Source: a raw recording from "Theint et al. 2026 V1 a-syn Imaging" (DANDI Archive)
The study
Lewy body dementias involve alpha-synuclein aggregates in cortical neurons and impaired visual perception. The authors inject primary visual cortex (V1) of Thy1-jRGECO1a mice with alpha-synuclein pre-formed fibrils, which seed aggregates, or a control solution, then image the awake mice through a cranial window over the following months.

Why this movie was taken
It is one of many recordings made to compare spontaneous and visually evoked activity between groups and over time. Here the awake, head-fixed mouse faces a black screen 3 months after injection; the file does not say which injection it got. Two-photon imaging of upper-layer V1 shows the red calcium indicator jRGECO1a, brighter when neurons and their processes fire; aggregates are not reported. Left: fluorescence. Right: same field, dF/F above each pixel's 30th percentile in this clip, 0% (black) to +67% (white); faint flickering grain is photon noise. Pixels 1.1 µm, each panel about 410 µm wide. The clip is a 60 s excerpt (raw frames 263-862 of 3000, 10 Hz), 4 raw frames averaged per frame (0.4 s), rigidly aligned and smoothed; depth motion and bleaching are uncorrected. It was not chosen for its content and may be uneventful.

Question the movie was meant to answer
Without visual stimulation, which neurons in this field change fluorescence, how often, and how are these changes distributed in space and time?

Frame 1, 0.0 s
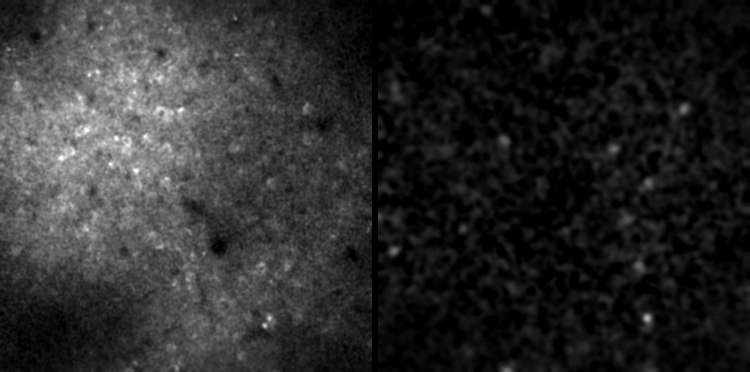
Layer 2/3 pyramidal neurons are probably the main cells here, since the Thy1 promoter drives jRGECO1a mostly in excitatory pyramidal neurons [PMC6181368] and the plane lies in upper-layer V1. Their somata sit in a haze of labelled dendrites and axons (neuropil), and the dark round and elongated gaps are probably blood vessels, which lack indicator. When a neuron fires, calcium enters through voltage-gated channels and binds the sensor's calmodulin domain, so jRGECO1a brightens within tens of milliseconds. It then fades quickly: in Thy1-jRGECO1a mice half the signal was lost in about 0.11-0.18 s [PMC6181368], so a burst can vanish between two 0.4 s frames. Single spikes may be missed at this averaging.

With a black screen, activity should come mainly from recurrent cortical input, thalamus and arousal or movement signals. The experiment asks whether seeded alpha-synuclein changes that activity; this mouse's injection is unknown and aggregates are not visible.

At the start, the network is sparsely active. Fewer than a dozen soma-sized spots rise modestly above baseline, spread across the field with no broad neuropil rise. Several of them match cell bodies in the fluorescence view, including the strongest, at a bright pair of structures, which supports real calcium signals. The other bright puncta show little dF/F, so they mark indicator content, perhaps the lysosomal accumulation reported for jRGECO1a [PMC4846379], rather than firing.

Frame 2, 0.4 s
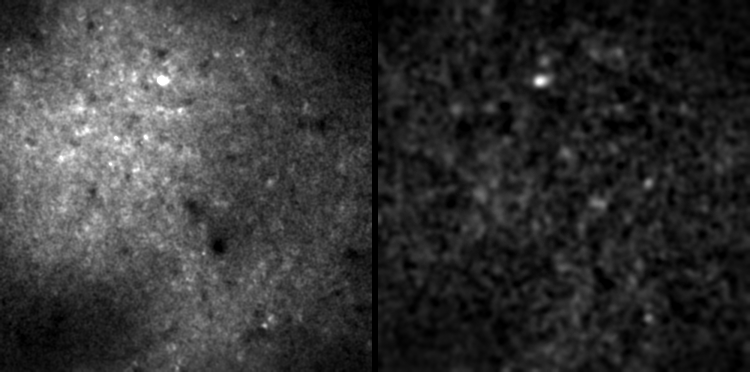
One neuron now fires strongly, probably a short burst of spikes. A soma-sized spot about 12 µm across, in the brighter upper part of the field, goes from near baseline to the top of the dF/F range within one 0.4 s step, and the same body becomes the brightest in the fluorescence view. Such a fast, local rise fits calcium entry during spiking better than a slow change in indicator content, although a single jRGECO1a peak cannot give a spike count.

Most of the cells raised at the start have faded toward baseline, consistent with small transients ending, while two on the other side of the field remain weakly raised. Activity has therefore passed to a different cell rather than spread from its neighbours. Neuropil brightens at the same time across the whole field, by a few percent and unevenly, not only around this cell. Weak shared input to many axons and dendrites could do this; the resting structure of the tissue stays the same, so nothing here points to a change of depth.

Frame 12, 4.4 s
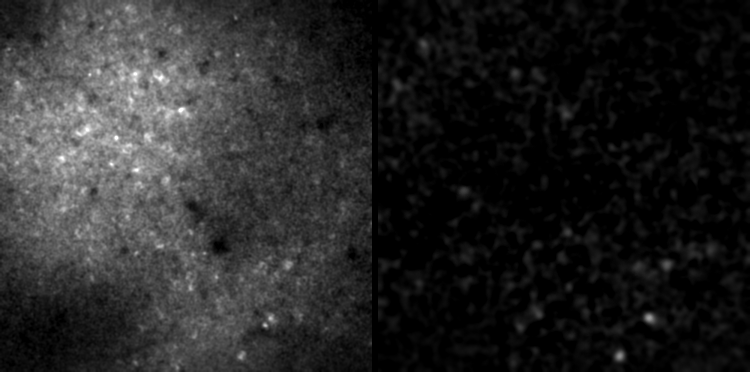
The network moves from scattered single-cell firing to a brief, loosely synchronous episode, then goes quiet. The strong burst falls to about a third of its peak by 1.2 s and to near baseline by 1.6 s, as expected once spiking stops. Small, changing sets of separated cells follow until about 2.4 s. Around 3.2-4.0 s, roughly a dozen somata brighten, mostly in the indicator-rich region, and the neuropil between them rises with them. Shared recurrent input or an arousal change could recruit cells this way.

The members are not in lockstep: beside the central vessel, one cell is active at 3.2 s and its neighbour clearly joins by 3.6 s. The neighbour is fading by 4.0 s while the first cell is still climbing and is now the strongest in the field, so it probably keeps spiking longest. It was also active at 1.2 s, so some neurons fire repeatedly. By 4.4 s it is nearly dark and neuropil dF/F has dropped widely, leaving two main active cells in the opposite part of the field; one had peaked at 1.6 s.

This loss within one frame is normal for jRGECO1a, and the resting tissue looks the same before and after, so the drop most likely marks the end of firing and of shared input.

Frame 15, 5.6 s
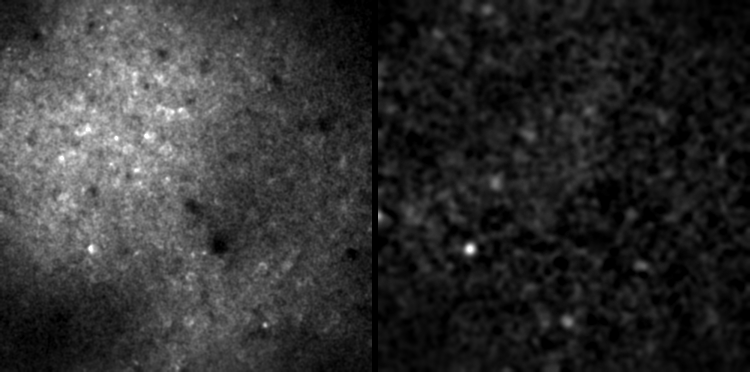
The network returns to sparse, asynchronous firing, with different neurons taking turns. Of the two cells active at 4.4 s, one drops to near baseline by 4.8 s and the other by 5.2 s, consistent with calcium clearing after spiking stops. A bright punctum beside the longer-lasting cell keeps its fluorescence after that cell dims, supporting the earlier reading that such puncta mark indicator content rather than firing.

In the indicator-rich region, one soma brightens at 4.8 s and fades by 5.2 s. Another, weakly raised at 4.4 s, rises again at 5.2 s and is quiet by 5.6 s, perhaps firing repeatedly. Near the shadowed margin, a neuron rises at 5.2 s and becomes the strongest in the field at 5.6 s. This two-step climb probably reflects continued spiking, since calcium adds up faster than it clears.

Neuropil brightens faintly across much of the field at 5.6 s, but without a matching wave of somata. Weak input that reaches many axons and dendrites yet drives few local cells to spike could explain it.

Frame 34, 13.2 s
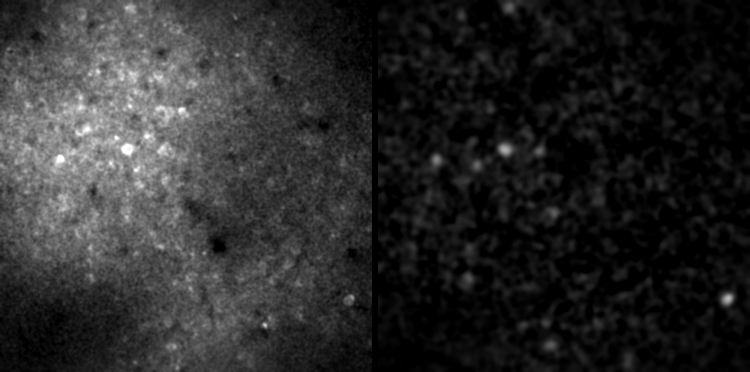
The network alternates between sparse firing by changing cells and two more loosely shared episodes, at 7.2-7.6 s and 12.0 s. The neuron by the shadowed margin dims by 6.0 s, when a lower-edge neuron reaches almost the top of the range, and at 6.8 s yet another cell leads. At 7.2-7.6 s about ten scattered somata and the neuropil rise together; the strongest lies at the paired bright structures, and two neighbouring cells beyond the vessel are raised in both frames. The margin neuron is weakly raised again at 8.0 and 10.8 s, so it probably fires repeatedly. Another neuron, below the central vessel, is active at 8.0 s, faint at 9.6 s, and raised from 10.4 to 12.0 s on and off, suggesting renewed or sustained spiking.

Activity is lowest near 9.2-9.6 s. Two distant neurons burst strongly at 10.4 s, and about ten scattered somata and the neuropil are raised at 12.0 s. Shared recurrent or arousal-related input could do this. By 13.2 s neuropil has fallen, yet two distant neurons are clearly active; the one near the field edge is ring-shaped, as expected when indicator is excluded from the nucleus.

One bright spot earlier grouped with inactive puncta now brightens, so it probably lies in or on an active soma.

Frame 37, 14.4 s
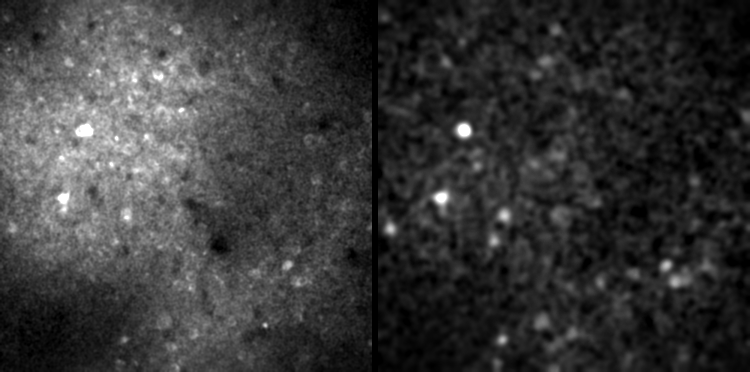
The network falls nearly silent and then recruits another loosely shared episode, stronger than the one at 12.0 s. By 13.6 s the neurons active at 13.2 s, including the ring-shaped edge cell, are near baseline, while two adjacent somata by the shadowed margin switch on. Both strengthen at 14.0 s, probably through continued spiking, and have largely faded by 14.4 s. Their pairing could reflect shared input, but one joint event cannot show a connection.

In the indicator-rich region, one neuron begins to rise at 14.0 s and reaches the top of the range at 14.4 s, when a second jumps up nearby. Several weaker somata join there and beyond the central vessel, so recruitment is scattered rather than a travelling wave.

Neuropil rises across most of the field at the same time, consistent with common recurrent or arousal-related drive. The margin pair loses over half its signal in one 0.4 s step, which is within the reported speed of jRGECO1a in these mice [PMC6181368], and the resting tissue looks unchanged, so the losses and the rise can be read as changes in activity.

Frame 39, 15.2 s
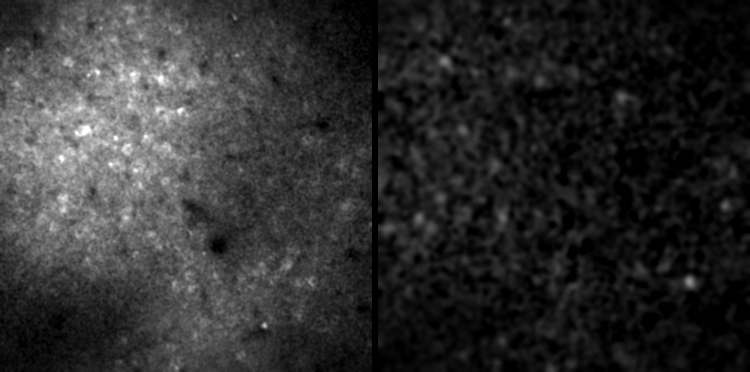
The shared episode winds down over about 0.8 s, and the network returns to sparse firing. The strongest neuron in the indicator-rich region is still bright but dimmer at 14.8 s and weak by 15.2 s, as expected when spiking stops and calcium is cleared. Its paired bright structures remain visible in fluorescence, so they reflect resting indicator. The second strong neuron falls sooner, to about half its peak by 14.8 s, so the first probably spiked a little longer.

Shutdown is not simultaneous. As those cells decay, a neuron near the far edge and one below the central vessel brighten at 14.8 s, then fade. Beyond the vessel, the signal shifts between two adjacent ring-shaped somata: one leads at 14.4 s, and its neighbour is the clearest active cell at 15.2 s. This suggests staggered firing, but not that one drives the other.

Neuropil falls broadly too, but more gradually than the somata, consistent with waning shared input.

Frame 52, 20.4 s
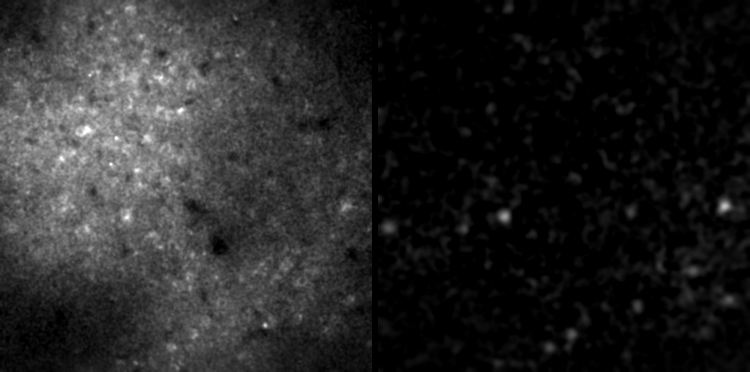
The network passes through a run of small, changing groups of active neurons, then another loosely shared episode at 19.6-20.0 s, and is sparse again by 20.4 s. In the indicator-rich region, two neighbouring somata and a third cell are raised at 16.0 s. By 17.6 s a different adjacent pair has taken over. One of that pair is raised again at 19.6 s without its partner, so neighbours can separate from one event to the next.

At 19.6 s more than a dozen somata are raised, the strongest outside the dense cluster, yet neuropil rises only modestly. By 20.4 s most have faded. One soma in the indicator-rich region and one near the far edge now lead; both positions were faintly raised at 15.2 s, suggesting renewed spiking.

Two cells at opposite field edges brighten together at 17.2-17.6 and 19.6 s, more weakly at 16.0 s, and dim between. They coincide more often than independent firing would give, so they may share an input, although cells at the field margin are also the first to suffer from small focus changes. The tissue as a whole keeps the same appearance, so the neuropil drop at 20.4 s most likely reflects falling input.

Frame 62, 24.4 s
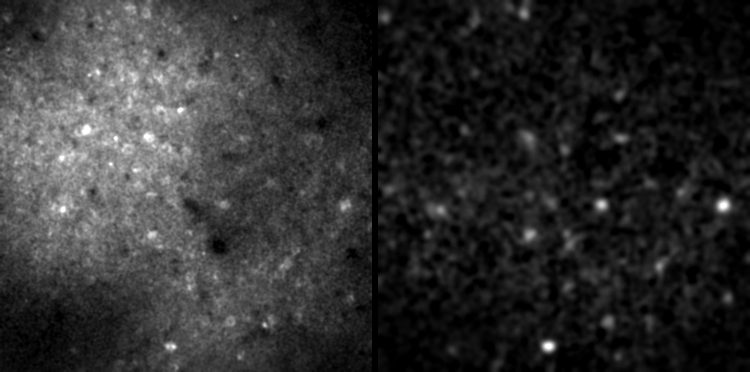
The network rotates activity through small sets of neurons, falls almost silent, then recruits another loosely shared episode at 24.0-24.4 s. At 21.2 s a ring-shaped soma near the upper edge fires strongly, with an elongated signal, perhaps two touching somata, near the opposite edge. Both have dimmed by 21.6 s, when a side-edge cell takes over and the indicator-rich soma that led at 20.4 s, quiet at 21.2 s, is raised again. Other cells lead at 22.4 and 23.2 s, so these look like separate bursts rather than spread between neighbours.

By 23.6 s only a corner neuron stands out. At 24.0 s about a dozen scattered somata rise at once, led by a lower-edge neuron that reaches the top of the range and has mostly faded 0.4 s later. At 24.4 s a similar number are raised but others lead, and neuropil is up, consistent with common recurrent or arousal-related drive. The far-edge neuron active at 20.4 s is strong again, and a cell beyond the central vessel, raised at 22.4 s, returns, so some neurons fire repeatedly.

The paired bright structures fade at 23.2 s and reappear at 23.6 s. Falling calcium or a small local focus change could do this, but the rest of the tissue does not shift.

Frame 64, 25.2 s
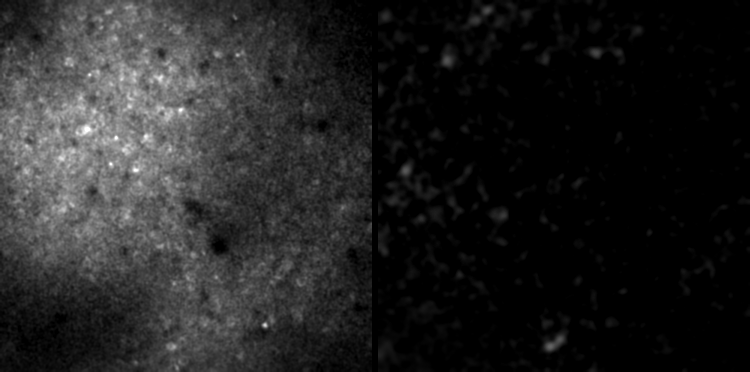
The shared episode collapses in about 0.8 s, but its cells do not switch off together. By 24.8 s the far-edge neuron and the one beyond the central vessel are almost at baseline, while a ring-shaped soma near the upper edge, the one that fired at 21.2 s, has just fired strongly again. Near the lower edge, the brightest soma of the episode fades more slowly, so it probably keeps spiking for longer. A nearby cell, only faintly raised at 24.4 s, becomes clearer beside a bright punctum; by 25.2 s it has dimmed but the punctum remains, again suggesting stored indicator rather than firing.

At 25.2 s no strong soma remains, and neuropil has dropped most completely beyond the vessel, with weak signal left in the indicator-rich side. Waning common drive could end the episode this way. The far-edge, beyond-vessel and upper-edge cells each lose about 75-85% of their signal in one 0.4 s step. That matches the clearance of jRGECO1a in Thy1 mice, which lose half their signal in under 0.2 s [PMC6181368], and the resting tissue is unchanged, so this silence is probably real.

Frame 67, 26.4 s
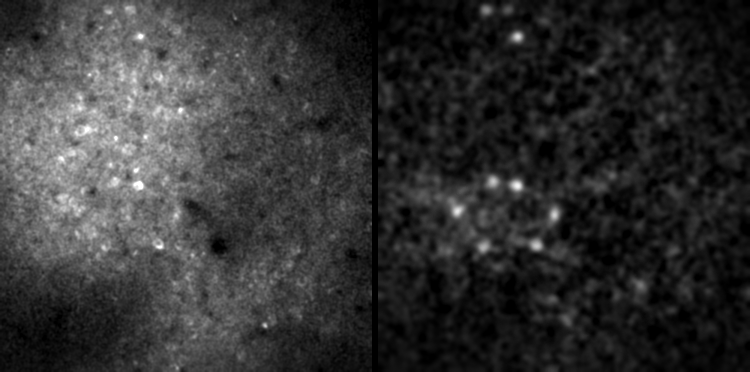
The network rebounds from near silence at 25.6 s into another shared episode, this time with an unusually local group of cells. At 26.0 s a neuron near the upper edge fires strongly and stays bright at 26.4 s, while a few weaker cells elsewhere rise and then fade.

By 26.4 s six separated somata stand out in a patch about 110 by 75 µm, between the indicator-rich region and the central vessel. Five were faintly raised 0.4 s earlier, so they probably kept spiking, whereas the strongest jumps from near baseline and becomes a bright ring in fluorescence. Their near-joint rise fits shared recurrent input better than one cell driving the rest, but the roughly circular layout may be chance.

Neuropil rises widely, most beside this group, as common drive would produce. The resting tissue around the cells stays as it was, so the recruitment is better explained by firing than by a new focal plane.

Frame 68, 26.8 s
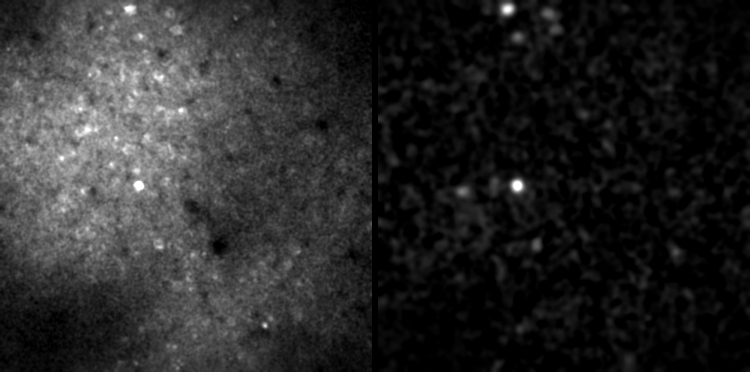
The local episode breaks up, leaving one of its six neurons firing while activity shifts to other cells near the upper edge. The group's strongest soma climbs to the top of the dF/F range, probably through continued spiking. Of its partners, one by the central vessel is dim, the nearest is only a faint trace, and three are near baseline. A weak spot appears close to one lost soma but displaced from it, so it is probably a different cell.

At the upper edge, a faintly raised neuron now fires strongly, its neighbour falls silent, two cells beside it rise weakly, and the neuron active since 26.0 s fades gradually.

Neuropil falls almost everywhere, as waning shared input would allow. Several somata vanish within one frame, which is within the range for jRGECO1a clearing after spiking stops. The persistent soma changes from ring to filled disc without moving, most simply because its calcium signal has grown strong enough to blur over the dark nucleus. The shared input was therefore probably brief, with one cell spiking beyond it.

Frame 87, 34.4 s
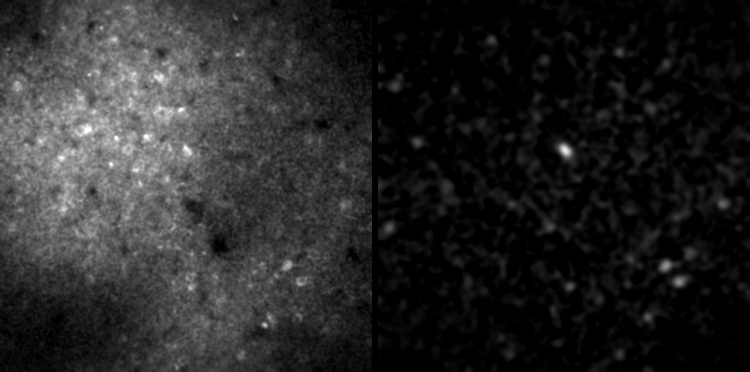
The network stays in rotating firing, with near silence at 28.0 and 31.6-32.0 s, then a busy stretch at 32.4-34.0 s. The strong neuron at 26.8 s is at baseline by 28.0 s, ample time for jRGECO1a to clear. About ten scattered somata are raised at 29.2 s, led by two in the indicator-rich region. One lies at the paired bright structures, so that site holds an active cell as well as resting indicator. At 30.4 s a neuron by the shadowed margin and one near the far edge lead.

From 32.4 to 34.0 s about ten somata are raised in each frame, yet neuropil stays very low, so many cells fire without a visible field-wide drive. A neuron roughly 50 µm from the margin cell is strong from 32.8 to 33.6 s. The one beside the lower-edge punctum is near the top of the range at 32.8 s, nearly dark at 33.2 s and strong again at 33.6-34.0 s, which is best read as two bursts. Two upper-edge cells join at 33.2 s.

At 34.4 s an elongated signal above the central vessel dominates, perhaps a soma with its proximal dendrite or two touching cells. Two adjacent ring-shaped somata beyond the vessel are also raised, as shared input might produce.

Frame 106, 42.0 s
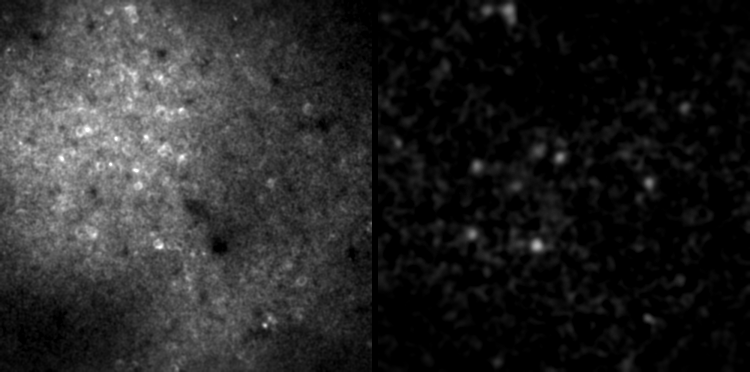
The network keeps rotating through sparse firing, adds neuropil rises at 39.2 and 40.4-40.8 s, then shifts to another small cell group. A soma in the indicator-rich region bursts strongly at 36.0 s. Another, modestly raised at 35.6 s, dominates at 36.8 s while neuropil is very low, so a cell can fire strongly without widespread drive. Beside the lower-edge punctum, a neuron fires weakly at 36.8 s, more strongly at 38.4 s and again at 40.0 s, with dark frames between, so these look like separate bursts.

About ten somata are raised with each neuropil rise. A neuron below the vessel is the strongest at 39.2 s. The cell at the paired bright structures and one near the upper edge are the strongest at 40.4 s, joined at 40.8 s by another indicator-rich neuron and one at the near edge. Most are near baseline at 42.0 s, ample time for clearance.

By then about six somata are raised, most of them near the vessel. Only the brightest clearly belonged to the 26.4 s group, so this is a new mixture rather than the same ensemble. One was active at 39.6 s but not 40.8 s, and another at 36.8 s, suggesting repeated firing.

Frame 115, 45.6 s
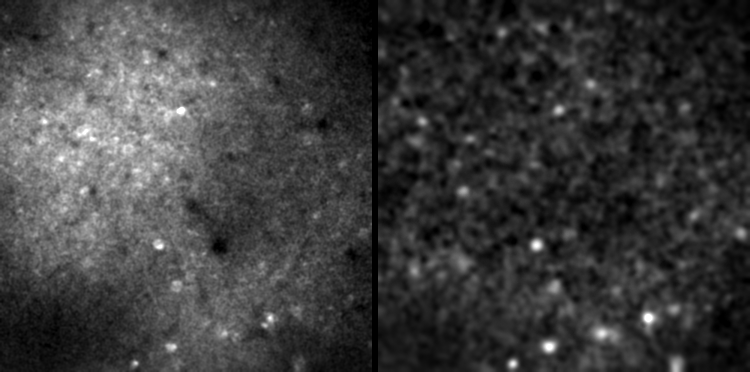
The network goes from sparse, rotating firing to near silence at 44.8 s, then enters the broadest episode so far at 45.6 s, with most of its strongest somata along the lower edge. One of these is probably firing in a sustained way: it appears at 44.0 s, strengthens by 44.8 s when neuropil is almost dark, reaches the top of the range at 45.2 s and stays strong at 45.6 s. Its neighbour beside the lower-edge punctum peaks at 44.0 s, fades, then rises again, while three more stand out only at 45.6 s. About twenty somata are raised in all.

The brightest vessel-side soma of 42.0 s flashes repeatedly: dim at 42.4, 44.0 and 44.8 s, raised at 43.2 and 44.4 s, and strong at 45.6 s. Its ring keeps its shape and place, and jRGECO1a can clear within 0.4 s, so these are probably separate bursts.

Neuropil jumps from near zero to about 10% dF/F across the whole field, as a strong common or arousal-related drive would produce. From 45.2 s the resting structure of the tissue also begins to change. Limb or body movement often shifts the cortex by several micrometres in awake mice [PMC7318612], so the animal may have moved, and depth motion may alter which cells appear.

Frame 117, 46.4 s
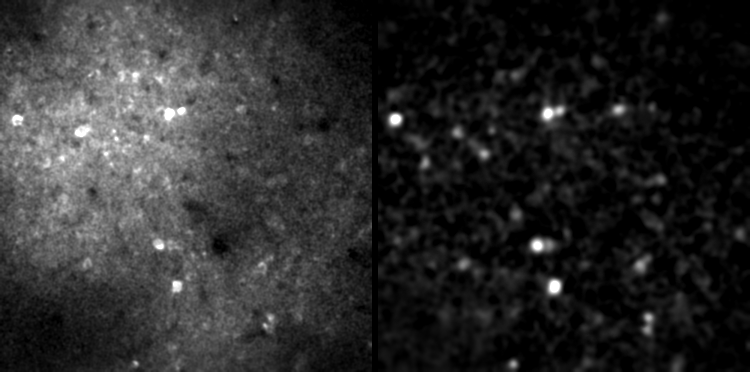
The broad episode holds its peak at 46.0 s, then the neuropil signal collapses within 0.4 s while many somata go on firing. At 46.0 s neuropil is as bright as at 45.6 s and about twenty somata are raised. The longest-active lower-edge soma is fading, but the one beside the lower-edge punctum stays strong. The vessel-side soma reaches the top of the range, and a neighbour about 50 µm away, modestly raised at 45.6 s, does the same and stays there through 46.4 s, probably through continued spiking. A cell by the shadowed margin peaks at 46.0 s and is weak again 0.4 s later.

At 46.4 s a ring-shaped soma near the side edge and another beside a bright punctum become strong. Both were partly raised at 46.0 s, so they climbed in steps, as renewed or continued spiking would produce.

Neuropil is low by then, so somatic firing outlasts the field-wide input or the movement that came with it. Part of the handover may not be neural: inactive parts of the tissue have changed appearance since 45.2 s and have not returned, so the plane has probably shifted and some cells may have come into focus while others left it.

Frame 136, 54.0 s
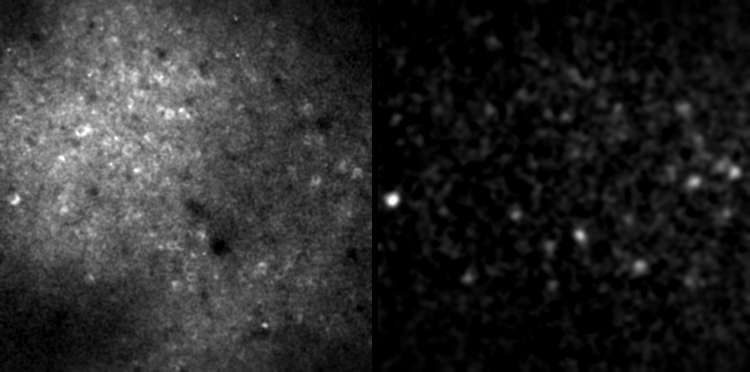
Many somata stay active for about 4 s after the surge while neuropil is dark, then the network returns to sparse firing near 50.4 s. From 46.8 to 49.2 s some 12-20 somata are raised per frame. The strong cells of 46.4 s fade one after another, and a neuron between the indicator-rich region and the far edge peaks at 47.6 s. In a touching vessel-side pair, one soma dims and its partner stays raised from 46.4 to about 49.6 s. A cell beyond the central vessel is bright from 47.2 to 50.0 s and again at 54.0 s. Earlier transients mostly lasted one or two frames, so these long signals are unusual.

Prolonged firing after an arousal or movement event could explain them. But the tissue is still in its changed state, recovering only partly after about 50 s. Several sites raised here were dim before, and others that often flashed have darkened, so a shifted plane probably adds to them.

At 51.6 s neuropil brightens broadly, with the strongest somata near the upper edge. By 52.8 s it is low, yet four somata are bright, including a vessel-side cell and a side-edge cell that also led at 46.4 s. At 54.0 s another side-edge cell, raised at 47.6 s, leads. These returns suggest repeated firing.

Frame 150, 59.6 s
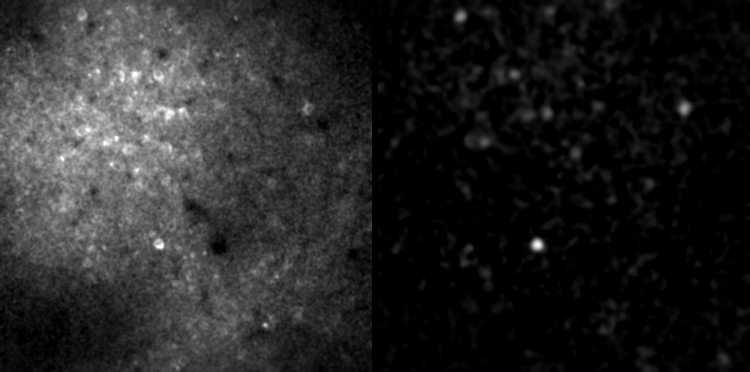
The network ends the clip in sparse, rotating firing, interrupted by one more broad episode at 55.2 s. By 54.8 s the side-edge cell has faded and a neuron by the shadowed margin leads, while one beyond the central vessel is raised. At 55.2 s about twenty somata are raised together across the field, with only a modest neuropil rise, and most have faded 0.4 s later. At 56.0 s neuropil is nearly dark, yet the neuron beside the lower-edge punctum is strong; it is weak by 56.4 s, consistent with calcium clearance. Indicator-rich somata then brighten, followed at 57.2-57.6 s by an upper-edge neuron and a close pair. At 59.6 s a ring-shaped soma on the near side of the vessel fires strongly, and the upper-edge cell, quiet at 58.8 s, is raised again, probably by renewed spiking.

A far-side neuron is raised through 56.0 s, absent until 58.8 s, then back; its ring brightens and dims with it, as repeated firing would give, though the tissue has not fully regained its earlier appearance and small focus changes remain possible.

Over the minute, activity was sparse and rotating, with loose shared episodes. A lasting shift from about 45 s makes rates hard to compare across the clip, which cannot reveal an alpha-synuclein effect.

